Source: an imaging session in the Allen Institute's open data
# An echo of the picture builds up in layer 4 of mouse visual cortex

When a picture is flashed again and again, visual cortex is expected to answer it less and less. In this mouse, one set of neurons did the opposite, and did so while the screen was blank. These cells lay at the depth of layer 4 in primary visual cortex, the main entry point for signals from the eye. They responded weakly when their preferred picture first appeared. Over the next 15 to 20 seconds, provided the mouse was running, they became more and more active in the grey gaps between flashes, and each new flash briefly switched them off. Late in a long series, layer 4 identified the absent picture almost as well as it identified a visible one.

This looks like a memory of the picture, and the mouse was doing a task that needs one. Yet the mouse performed no better when the signal was strong. My best guess, unconfirmed here, is that it is closer to an afterimage.

## The circuit and the experiment

Primary visual cortex (V1) receives input from the thalamus mainly in layer 4. Layer 4 drives layers 2/3 above it, and layer 5 below sends much of the output. The neighbouring lateromedial area (LM) is one of V1's main cortical targets.

Excitatory neurons carrying the calcium indicator GCaMP6f were imaged about 11 times a second at four depths in each area. In V1, I take the planes at 79 and 183 µm as layer 2/3, 269 µm as layer 4 and 373 µm as layer 5, judging by depth. In LM, 79 and 171 µm count as upper, and 277 and 355 µm as deep. There were 856 cells, not counting those that appeared twice. Responses are given as a percentage rise in fluorescence or as calcium events, which mostly reflect bursts of spikes. Ranges in brackets are 95% confidence intervals.

The mouse, a 16-week-old male, watched one of eight natural pictures flash for 250 ms, followed by 500 ms of grey. It earned water by licking when the picture changed. One flash in about 25 was omitted. The pictures were familiar from 13 earlier sessions.

Two habits of this animal shaped what could be learned. First, it often licked too early, which postponed the change. A series of one picture lasted a median of 15 flashes, but 85 series exceeded 20 and one reached 118. Second, it worked for 49 minutes, running most of the time at about 26 cm/s, and then abruptly quit. Before quitting it reported 130 of 177 changes (73%, against 29% false alarms on sham changes). Afterwards it reported none of 64.

## Many selective cells are most active when the picture is gone

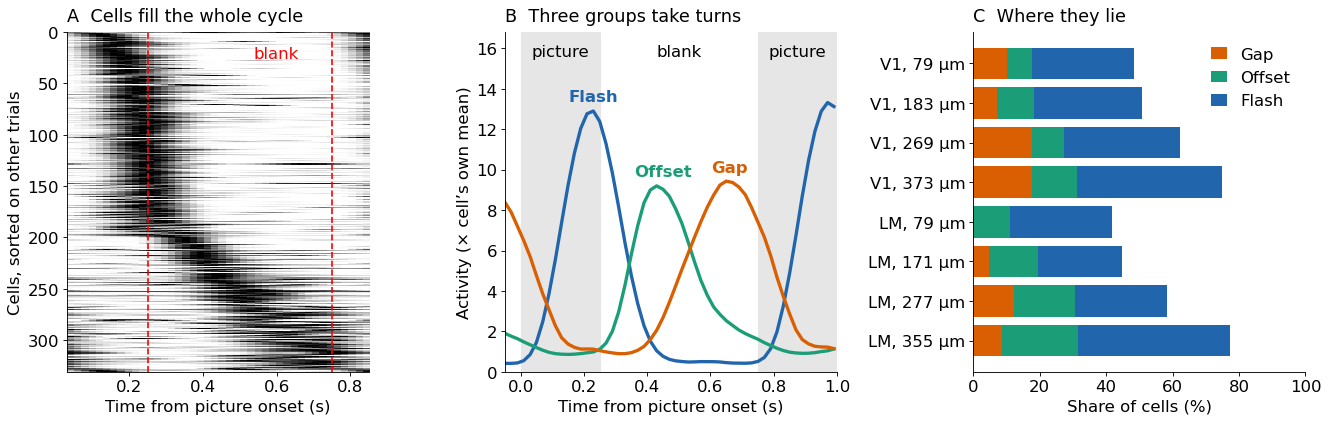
Activity was sparse. The median cell produced 1.4 calcium events a minute, and about 1% of cells produced one on any given flash. Even so, 490 cells (57%) distinguished the pictures, and 69% of those reached half their best response for only one of the eight. The remaining cells were not blind: 40% of them responded reliably to a film shown after the task.

The selective cells divided the cycle among themselves. The 286 **flash cells** peaked about 0.23 s after the picture appeared. The 104 **offset cells** peaked at 0.43 s, shortly after it vanished. The 100 **gap cells** peaked at 0.65 s, just before it returned. Thus 42% of selective cells did most of their signalling in front of a blank screen. Offset and gap cells grade into one another, but a cell's timing and preferred picture generally held on separate trials.

Gap cells made up 18% of the population in both layer 4 and layer 5 of V1, against 8% in layer 2/3 and 7% in LM. Every picture had its own gap cells.

The likely reason for this turn-taking is that the return to grey is itself a visual event. Wherever the picture was bright the screen darkens, and wherever it was dark the screen brightens. That could explain the offset cells. The gap cells need something slower.

## Layer 4 accumulates a trace of the repeated picture

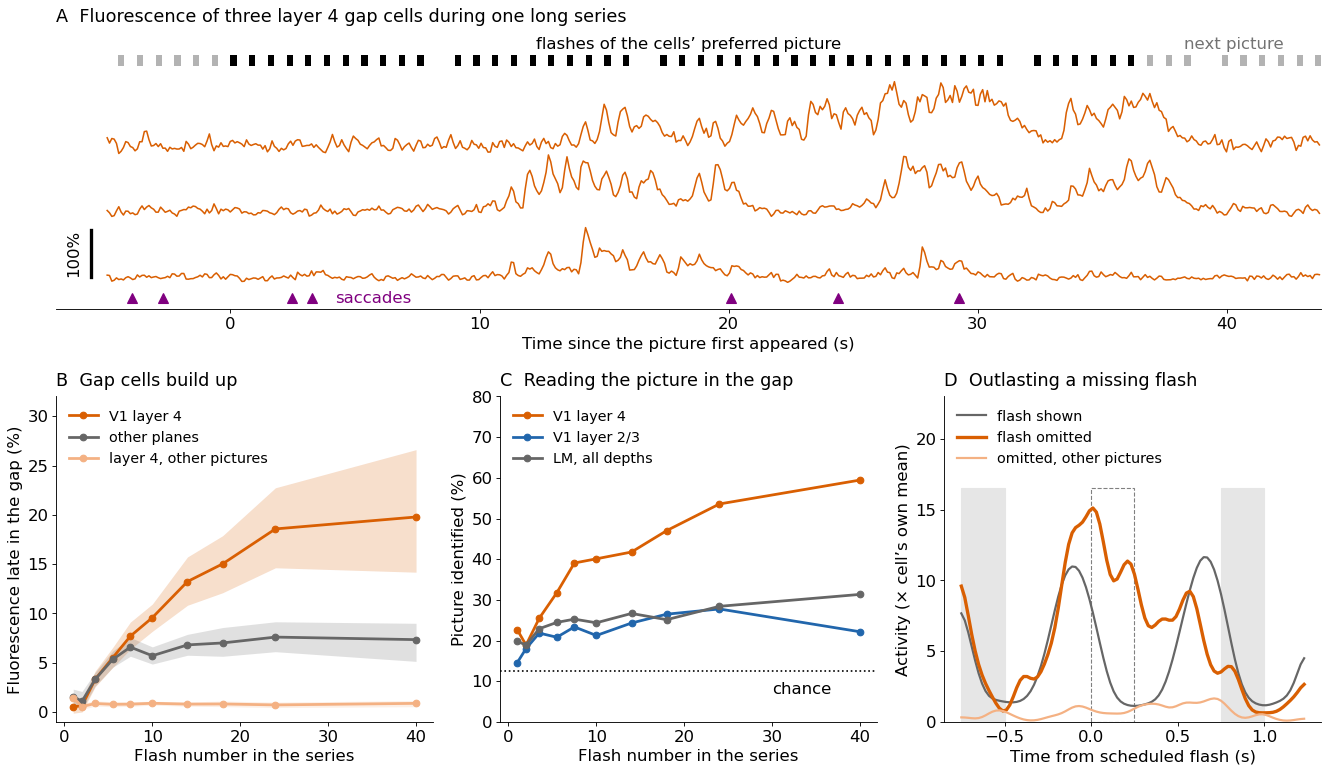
After the first flash of their preferred picture, layer 4 gap cells were only about 1% brighter than baseline. By flashes 5 to 8 they reached 6.6%, and beyond flash 20 they reached 19%. The growth between those last two stages was 2.9-fold (2.2–3.8), and the whole rise had a time constant of about 13 s (8–24). Of the 47 gap cells in this layer, 41 grew in this way. During series of other pictures the same cells stayed near 1%. Individual cells came on in episodes, as in the three strong examples above, so the smooth rise is an average.

The prolonged growth belonged mainly to layer 4. Gap cells in the other planes, taken together, rose over the first few flashes and then nearly levelled off, growing only a further 1.25-fold (0.98–1.52).

The trace was informative. From the last 200 ms of the gap, the 264 layer 4 cells identified the picture on 23% of first flashes and on 57% of flashes beyond the twentieth, where chance is 12.5%. With the picture actually on screen, they managed about 64% in the longest series. Similar numbers of cells in V1 layer 2/3 or in LM reached only 25% and 30% in the gap. The advantage of layer 4 persisted when planes were compared at 90 cells each.

The trace built up only with running. When the mouse stood still after quitting, the cells stayed near 2% however often the picture was repeated. Their near silence at the start of a series also owed much to the mouse stopping to drink. After a missed change, when it ran on, they averaged about 7% over flashes 2 to 4, and about 20% late in the few such series that ran long.

Running did not explain the later growth, however. That remained about twofold or more when the mouse was running and not licking, when gaze was matched, and within the long series alone. It followed the number of flashes rather than the time since a reward, and survived allowance for pupil size, brain motion and time in the session. The neuropil, the mesh of fibres around each cell, brightened by only about 1%. Nor was calcium simply piling up, because the chance of a fresh event in a gap rose from 6% to 15%. The probable mechanism is a slow process, specific to the picture, that each flash charges a little further.

## The trace outlasts a missing flash but does not predict success

When a flash was omitted, layer 4 gap cells carried on. At the moment the picture would normally have silenced them, they were at roughly ten times their average activity. More than a second after the last picture had vanished, they were still at five or six times. Layer 4 identified the missing picture in 39 of the 68 omissions that came after at least 12 flashes (57%), but in only about a quarter of early omissions.

There was little sign of a general alarm at the omission. Only about 5% of cells were reliably more active than in an ordinary cycle. Most lay at 269 µm or deeper, and nearly half were gap cells. Many were also active when the mouse ran in front of a steady grey screen, so they may simply be released when no picture suppresses them. By contrast, VIP inhibitory neurons in this task are known to respond to omissions regardless of the picture (Najafi and colleagues, iScience, 2025).

The mouse gained nothing measurable from the trace. It reported 70%, 80% and 72% of changes after short, medium and long series. The clarity of the trace just before a change was the same for hits and misses.

What, then, is it? Primate retinal ganglion cells are known to rebound after a prolonged stimulus, supplying a signal for negative afterimages (Zaidi and colleagues, Current Biology, 2012). A picture flashed on the same patch of retina could gradually adapt it, so that uniform grey comes to act as the picture's negative. That would explain why the signal grows slowly, why it is strongest in the input layer, and why the real picture cancels it.

Two observations fit less well. First, a saccade, a quick jump of the eye, should disrupt an afterimage's match to the picture. Gap fluorescence was 24% lower (7–40%) within 3 s of a saccade than after a steady gaze, but it tended to be low beforehand too, and did not reliably fall across the saccade itself. Second, the trace faded much faster than it grew. One flash of a new picture removed about 60% of the old picture's gap activity when the mouse ran on, and about 90% when it stopped to drink. A rebound from inhibition in the thalamus or cortex, or a learned expectation of the picture, remains possible.

## Upper V1 responds to an eye movement much as to a new picture

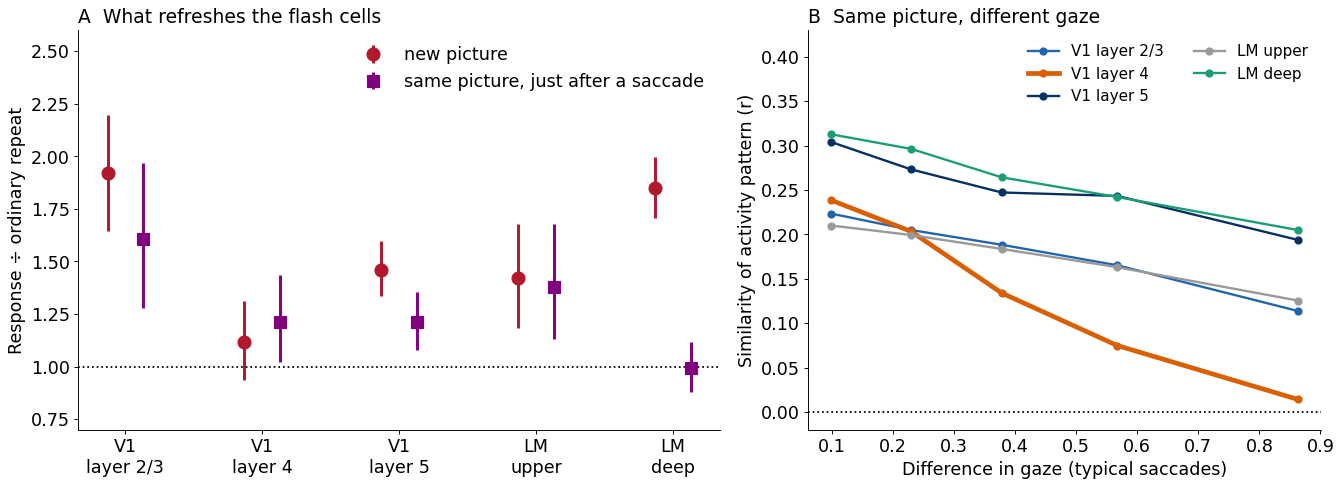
Flash cells showed the standard effect in this task. They responded 1.6 times as strongly to a new picture as to a repeat, and most of the decline came within the next two flashes. Earlier work attributes this to short-term synaptic depression and proposes it as the memory that mice use here (Hu and colleagues, PLoS Computational Biology, 2021). On that view a change recruits rested synapses, so a large response means that something is new.

That scheme has a weakness, because moving the eye should also put the picture onto rested inputs. This mouse made about ten saccades a minute while working. In V1 layer 2/3, a new picture raised the response 1.9-fold (1.7–2.2), and the same old picture just after a saccade raised it 1.6-fold (1.3–2.0). The saccade boost came mostly from cells that preferred the picture on screen, and licks without a saccade produced no clear boost. A movement signal may contribute, since saccades also doubled this layer's calcium events in front of a steady grey screen.

Upper LM responded equally to the two events, at 1.4-fold each. Layer 4 flash cells, picked out mainly by their response to repeats, barely favoured a new picture (1.1-fold). The layer as a whole did, with 2.4 times as many calcium events against 2.7 times in layer 2/3.

Deep LM told the two events apart. Its flash cells responded 1.85-fold (1.7–2.0) to a new picture and 1.0-fold (0.9–1.1) after a saccade. The mouse was not fooled either: it began licking on 3% of flashes that followed a saccade, against 13% of other repeats.

Receptive fields are known to be larger in LM than in V1. A small shift of the eye may therefore leave a deep LM cell with the same tired inputs, making it a better detector of real change. This is tentative. It rests on 29 cells, and the size of the contrast depends on how activity is measured.

## Gaze reshapes the pattern, and neighbours share little

Layer 4 was tied to eye position more tightly than any other population. When the same picture returned with the eye in nearly the same place, its pattern of activity across layer 4 correlated at 0.24 with the earlier one. When gaze differed by most of a typical saccade, the correlation was near zero. Elsewhere it fell only from 0.21–0.31 to 0.11–0.20. Small receptive fields in the input layer, pooled at later stages, would produce this difference.

The pattern also changed with time. With gaze matched, patterns across all cells correlated at 0.27 when less than 10 minutes apart and at 0.16 when more than 30 minutes apart. The average flash response hardly changed, ending the working period at 92% (81–106%) of its early size. Slow shifts in excitability could do this, but so could a slow shift in focus: the V1 tissue slid 11–16 µm sideways under the microscope over the same period.

From flash to flash, cells fluctuated almost independently once picture, running and pupil were accounted for. Correlations averaged about 0.006 within a plane, 0.005 between depths and 0.003 between areas, against 0.0001 for mismatched trials. They fell from 0.009 for cells 20–50 µm apart to about 0.005 beyond 200 µm. Sparse events make all such values small.

Layer 4 gap cells that preferred the same picture were more coherent. They correlated at 0.038, against 0.011 for comparable flash cells in that layer, though about 30% of this came from their common build-up. Like-tuned flash cells in V1 layer 5 and deep LM were just as coherent, at 0.03–0.04. The gap cells were not neighbours, lying 185 µm apart on average where chance predicts 186 µm. A shared input could bind such scattered cells without any connections among them.

## Responses rise and fall with running, most of all in layer 4

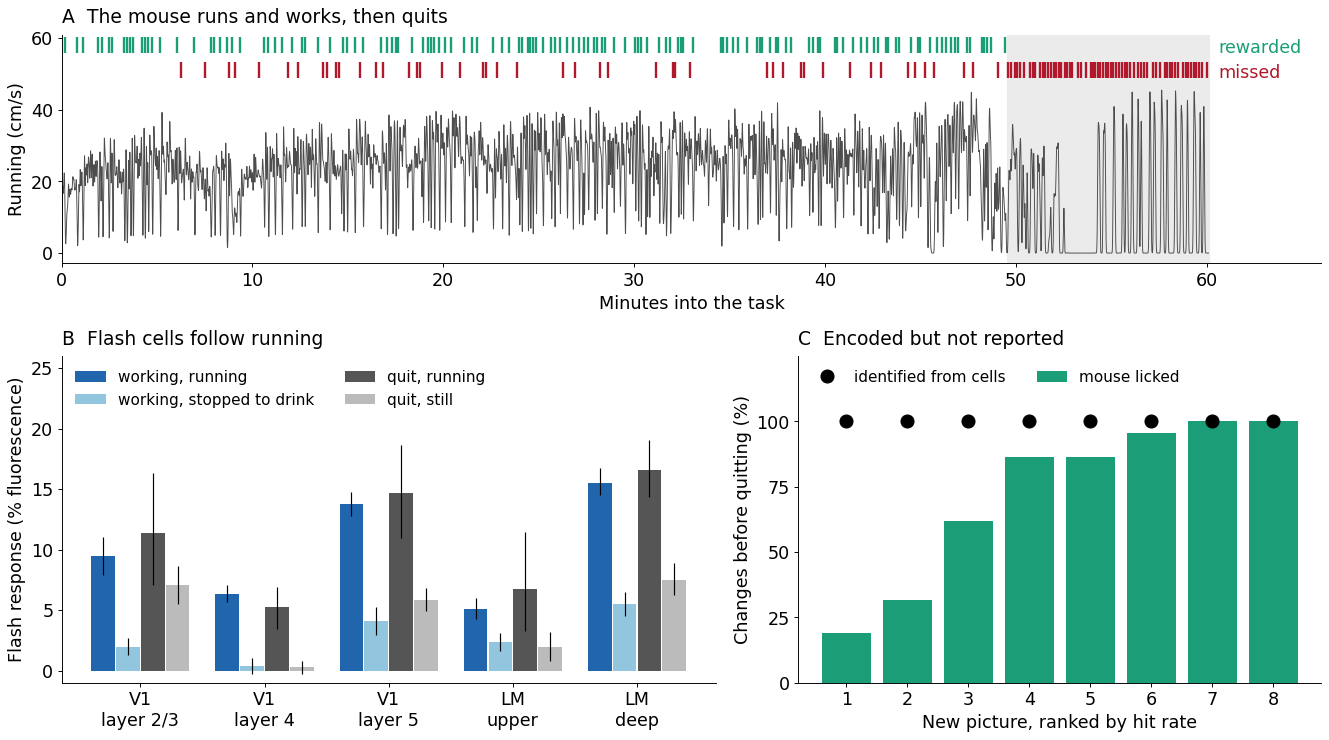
After quitting, the mouse alternated between short sprints and standing still, which separated movement from working for water. During the sprints, flash cells responded at 1.08 times (0.88–1.28) their level during running in the task. Calcium events were larger by about half, with a wider pupil and a shifted gaze. The preference for a new picture also survived, at 1.6-fold. Giving up did not in itself turn the cortex down.

When the mouse stood still, its pupil narrowed and flash responses fell to 40% (32–51%) of their size during sprints. Running and arousal are known to raise visual responses in mouse cortex, but the layers here differed widely. V1 layer 2/3 kept 62% of its response and upper LM about a quarter, whereas layer 4 kept only 5–19%, depending on the measure. Its collapse held with gaze matched.

Responses also fell when the working mouse stopped to drink. Flash cells dropped to 26% of their running response, those in V1 layer 2/3 to about 20% and those in layer 4 to 6%. After a missed change, when the mouse ran on, there was no such collapse. Much of what looks like strong adaptation just after a rewarded change therefore goes with stopping and drinking.

Layer 4 cells, gap cells included, may sit close to their threshold for bursts and need the extra drive that accompanies running. Their silence in calcium does not mean that they stopped spiking, especially as the layers they feed went on responding.

## The cortex encoded the changes that the mouse missed

While it was working, the mouse's errors depended heavily on which picture arrived. It reported 86–100% of changes to five of the pictures, but only 19% and 32% of changes to two others.

The recorded cells had no such blind spots. The two neglected pictures evoked as much activity as the rest (ratio 1.02, 0.82–1.27). The population identified the new picture on every change before the mouse quit, including all 47 misses, and on 94% of changes afterwards. For a given picture, hits brought somewhat more calcium events than misses, but fluorescence did not confirm the difference.

The failure therefore probably lay in how the signal was used, or in parts of the visual field not sampled here. The mouse also made its fewest premature licks during those two pictures, on 4% and 8% of flashes against 9–14% for the others. That suggests a reluctance to lick at them more than an inability to see them.

## What this session adds

In this one animal, repetition changed the cortex on two time scales. Within a second or two it weakened responses to the picture. Over tens of seconds, while the mouse ran, it built a signal for that same picture in the gaps, concentrated in the input layer and only faintly echoed above it. Activity that persists through a delay and identifies a stimulus is often read as working memory. Here it had both properties, with no detectable benefit to behaviour.

The layer 4 result comes from a single field of view, so it could partly reflect that patch of cortex. The afterimage account makes a direct prediction: a gap cell should respond promptly to the photographic negative of its preferred picture, even in a mouse that has never learned the task.

